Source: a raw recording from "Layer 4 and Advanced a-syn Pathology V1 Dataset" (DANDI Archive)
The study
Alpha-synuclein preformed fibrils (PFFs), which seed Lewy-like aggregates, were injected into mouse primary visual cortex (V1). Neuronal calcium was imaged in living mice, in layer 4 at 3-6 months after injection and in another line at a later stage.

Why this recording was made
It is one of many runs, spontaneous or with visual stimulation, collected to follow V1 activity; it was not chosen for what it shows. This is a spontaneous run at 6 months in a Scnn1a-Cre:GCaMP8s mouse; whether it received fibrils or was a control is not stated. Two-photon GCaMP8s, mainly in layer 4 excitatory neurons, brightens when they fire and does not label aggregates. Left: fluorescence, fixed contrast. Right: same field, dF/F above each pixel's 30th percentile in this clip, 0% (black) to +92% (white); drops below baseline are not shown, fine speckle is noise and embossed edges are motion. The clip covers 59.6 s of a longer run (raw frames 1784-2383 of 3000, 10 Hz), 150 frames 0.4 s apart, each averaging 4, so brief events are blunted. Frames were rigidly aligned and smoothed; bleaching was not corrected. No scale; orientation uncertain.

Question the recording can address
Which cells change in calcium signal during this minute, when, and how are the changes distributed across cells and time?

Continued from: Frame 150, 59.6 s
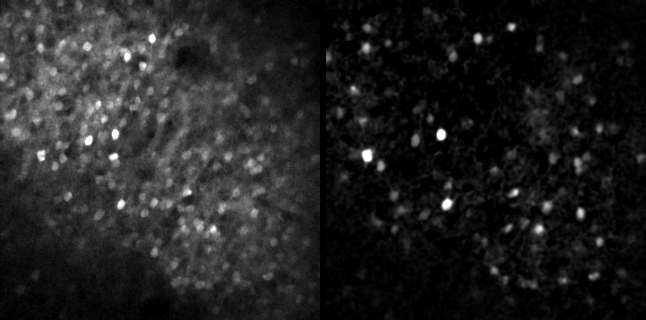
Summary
Layer 4 excitatory neurons combine thalamic input with local recurrent excitation, and GCaMP8s reports the calcium that enters when they fire. Over this minute the population alternated between sparse somatic activity and field-wide neuropil rises, which probably reflect pooled synaptic and axonal activity (PMC5519560). Surges came irregularly, including near 3.2, 6.0, 7.6, 20.4, 22.8, 30.8, 35.6, 38.8, 44.4, 48.4 and 56.0-57.6 s, the largest raising neuropil by about a quarter. Lulls followed, notably at 24.0, 33.6, 46.0 and, deepest, 50.4 s. Strong neurons were few and changed from surge to surge. Some led the neuropil and others outlasted it: a lower soma stayed bright from 8.4 to 14.8 s, one in the upper dense tissue from about 10 to 20.8 s, and two near the lower margin from about 34 s into the 50.4 s lull, probably by firing repeatedly. Slight sideways movement accompanied some surges, but resting somata kept their brightness and contrast in most, so focus shifts explain little of them. The exceptions are 31.6 and 56.8 s. Rises at 30.0, 41.2-42.0 and 47.2-47.6 s, in nearly still tissue, are the best evidence for real shared input.

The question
The movie answers this partly. Calcium changes are sparse and staggered across somata, with no fixed set staying strong throughout: the strong cells at 0.0, 16.4 and 59.6 s largely differ, and most pairs of surges share only a few strong cells. They are scattered through the labelled tissue, with repeated strong responses in the dense region, the lower row and the far side. Neuropil changes are shared and recur every few seconds. Compact somata in steady tissue at 16.4, 40.4 and 45.2 s are the most reliable evidence. Blur and dimmed somata at 31.6 and 56.8 s, and displacement through much of 51-59.2 s, make cell identity and amplitude less certain there. Averaging hides brief events and exact order, and treatment is unstated, so no fibril effect can be inferred.

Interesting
1. Neuropil surges are only weakly tied to sideways tissue displacement: the two rise together more than expected by chance, yet some surges occur in still tissue. Running or arousal could drive both. I am fairly confident that displacement does not create most of the signal, but not of what links them. Recording locomotion, pupil and a calcium-independent red marker, with axial motion tracking, would separate these.

2. Neighbouring somata sometimes trade activity, as at 47.2-47.6 s in steady tissue and, less cleanly, from about 57.2 s to the end. Local inhibition or different inputs could produce this, though chance among many cells could too. My confidence is moderate that the opposite trends are neuronal and low on mechanism. Pairwise correlations against time-shuffled data, then silencing of interneurons, would test it.

3. A few neurons stay raised for several seconds, two for over fifteen, through neuropil lulls. They could have sustained input or high intrinsic excitability; slow calcium clearance is an alternative, though unlikely for the longest. I am moderately confident of repeated firing. Faster imaging with cell-attached recording would test it, and comparing their frequency in blinded fibril and control mice would show any link to pathology.

